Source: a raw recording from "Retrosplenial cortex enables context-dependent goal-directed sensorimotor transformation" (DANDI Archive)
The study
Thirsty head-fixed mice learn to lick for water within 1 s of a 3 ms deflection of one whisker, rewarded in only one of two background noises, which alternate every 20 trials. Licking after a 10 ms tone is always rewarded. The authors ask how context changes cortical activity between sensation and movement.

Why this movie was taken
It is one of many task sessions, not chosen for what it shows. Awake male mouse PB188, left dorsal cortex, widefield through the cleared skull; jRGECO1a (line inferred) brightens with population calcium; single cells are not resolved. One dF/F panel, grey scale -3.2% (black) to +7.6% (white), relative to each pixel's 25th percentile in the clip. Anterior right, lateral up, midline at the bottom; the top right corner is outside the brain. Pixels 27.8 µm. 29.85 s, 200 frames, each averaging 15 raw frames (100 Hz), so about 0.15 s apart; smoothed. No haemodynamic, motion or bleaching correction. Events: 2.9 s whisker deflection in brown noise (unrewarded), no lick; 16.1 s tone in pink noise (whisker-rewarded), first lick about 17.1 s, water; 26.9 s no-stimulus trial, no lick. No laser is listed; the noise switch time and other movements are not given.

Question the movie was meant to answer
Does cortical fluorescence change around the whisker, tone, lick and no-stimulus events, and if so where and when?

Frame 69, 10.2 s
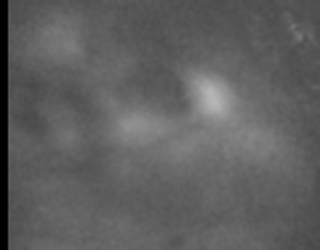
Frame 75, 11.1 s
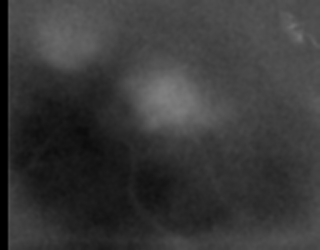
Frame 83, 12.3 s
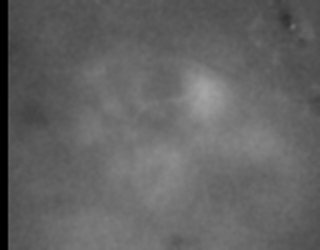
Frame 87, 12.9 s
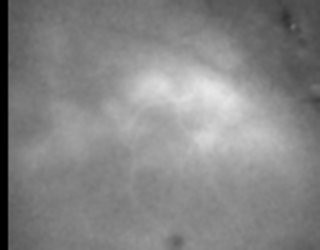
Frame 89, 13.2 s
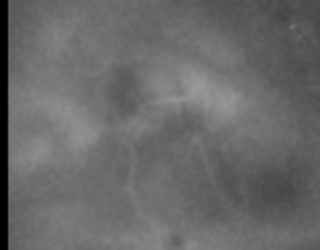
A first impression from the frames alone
Probable auditory patch lights up without a listed tone, in the interval that must contain the noise switch. Seen: a rounded posterolateral patch is raised at 10.2, 10.9 and 11.1 s, and stands out at 11.1 s while posterior and medial cortex is deeply low. It lies close to the patch that rises after the tone. From the background: the noise is brown at 2.9 s and pink at 16.1 s, so the context switched in between, at an unlisted time. Inference: the patch may report the sound change, and the broad active state from about 12.3 s could be a later arousal or context-update response. Against this, weaker spots in similar tissue appear at 0.8 and 23.9 s, so spontaneous auditory activity is a real alternative.

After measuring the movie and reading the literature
Auditory-area patch brightens with no listed tone
A spot at or beside a mouse's hearing cortex brightened for nearly two seconds with no tone listed; it is most likely ordinary ongoing brain activity, since 42 other such brightenings away from listed events were counted in five short clips.

The test that would decide this, aligning auditory cortex to the noise-switch time, could not be run: the time is not in the record, I found no statement of when in the interval the noise changes, and none of the five other movies contains a documented switch.

What is seen is one patch, about 1 mm wide, at or just behind auditory cortex. It begins at 9.3-9.45 s, peaks at 9.9 s, fades by 10.65 s and returns at 10.8-11.1 s. At 10.2 s, the first reader's start, it is already falling. At 11.1 s it stands out because the surrounding cortex dropped faster. Its local contrast is like the tone's, with a centre about 0.6 mm posterolateral at first.

Such brightenings are common. With the same rule, this is 1 of 43 auditory-area events away from listed events in five calcium clips, and 1 of 5 such onsets between 2.9 and 16.1 s in this clip. Its shape is unlike the tone's: a climb of about 0.6 s, then decay and return, against a rise in one or two frames.

Several measurements go against calling it ordinary. It is the longest and highest event in this mouse's two clips (12 frames, 1.52; elsewhere at most 9 frames and 1.38), although PB185 comes close and PB190 exceeds it. My first idea, that a movement or motor rebound drives it, failed: 4 of 12 motor upstrokes here and 1 of 14 in the mouse's other clip are followed by an auditory event, about chance or below.

Could processing have made it? The per-pixel 25th percentile is a constant and cannot create a change in time; there are no repeated frames and the patch is not clipped. The display does clip tongue/jaw cortex at 9.15 s, and 0.15 s averaging hides any 100 ms onset. Without haemodynamic correction, blood is not excluded: the tdTomato clip shows one event (0.82, three frames), smaller and shorter. The excerpt was not chosen for this event, but the event was chosen after being seen.

The idea under test is in the source paper: auditory cortex activates within 100 ms of a context transition, with a direction-dependent retrosplenial component (Figure 3-figure supplement 5A). Only this unaligned single event is left, and it adds nothing yet.

I put spontaneous activity at about 75% and a switch response starting near 9.3 s at about 15%. The broad brightening from 12.3 s has no support as a context update; similar rises occur at 0-2 and 5-6 s.

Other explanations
1. Response to the brown-to-pink switch at about 9.3 s: about 15%, untested. For: the switch lies in 2.9-16.1 s; the paper reports auditory activation within 100 ms of switches; the two-frame local step at f64 (0.99) is among this clip's largest seven, and the patch is this mouse's longest. Against: slow climb, weak tone-map match in the first episode, no retrosplenial surge (-0.71 to 0.13%, f62-64), and four other free onsets in the window. The first does not exclude a switch response to a sustained sound.
2. Switch within 10.2-11.1 s as first written: about 3%. The patch was up by 9.45 s and falling at 10.2 s.
3. Unlisted sound: about 4%. The auditory ROI also steps at 17.4 s, after lick and water (1.22 to 2.49); that cause is untested too.
4. Movement or blood: about 3%. The tdTomato clip shows one such event (0.82, 3 frames), so this is not zero; the patch here is higher and longer. The motor link failed its test.
5. The 12.3 s active state as context update or arousal: no support found; similar broad rises at 0-2 and 5-6 s, not tested further.

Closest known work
Nearest, opened: PMC13313688, same dataset; switch-aligned auditory activation within 100 ms, as an average with known switch times. Left as new: only this one unaligned event, which is not evidence of anything beyond it.
PMC13326863 (opened, abstract and passages): some auditory cortex neurons modulated by spontaneous whisking twitches; two-photon cells. My motor-link test did not support that origin here.
PMC8186908 (opened, passages): evoked auditory population responses recapitulate stereotyped spontaneous ones; slice and in vivo, not awake widefield.
PMC5328594 (opened, passages): spontaneous widefield activity motifs, anaesthetised and awake, without visual or auditory stimulation; I did not find an auditory patch singled out.
PMC11136495 and PMC9427107 (not opened, abstracts only): repertoire of cortical motifs; audiovisual task switching and auditory cortex.

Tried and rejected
- Movement/motor-linked onset (my first reading): 4 of 12, 1 of 14 and 1 of 3 motor upstrokes followed by an auditory event, near chance (27-30%); dropped.
- Tone-map template: recovered the tone in main (r 0.59, by construction) and PB185 (r 0.56-0.64) but matched no-tone frames as well (up to 0.61 same mouse, 0.72 in PB185); cannot identify a sound.
- Frame-difference matching for a switch elsewhere in 3-16 s: a no-tone frame at 20.1 s scores 1.18, above the tone; no usable signature.
- Raw auditory trace alone: follows surrounding cortex, so local contrast was used.
- Band-pass peak finder: caught by the field edge in many frames; only interior peaks used.
- Event counting takes the maximum over 20 positions and is liberal; it finds the tones in main and other2, and 1 event in tdTomato.
- Searches gave no closer report than the source paper.

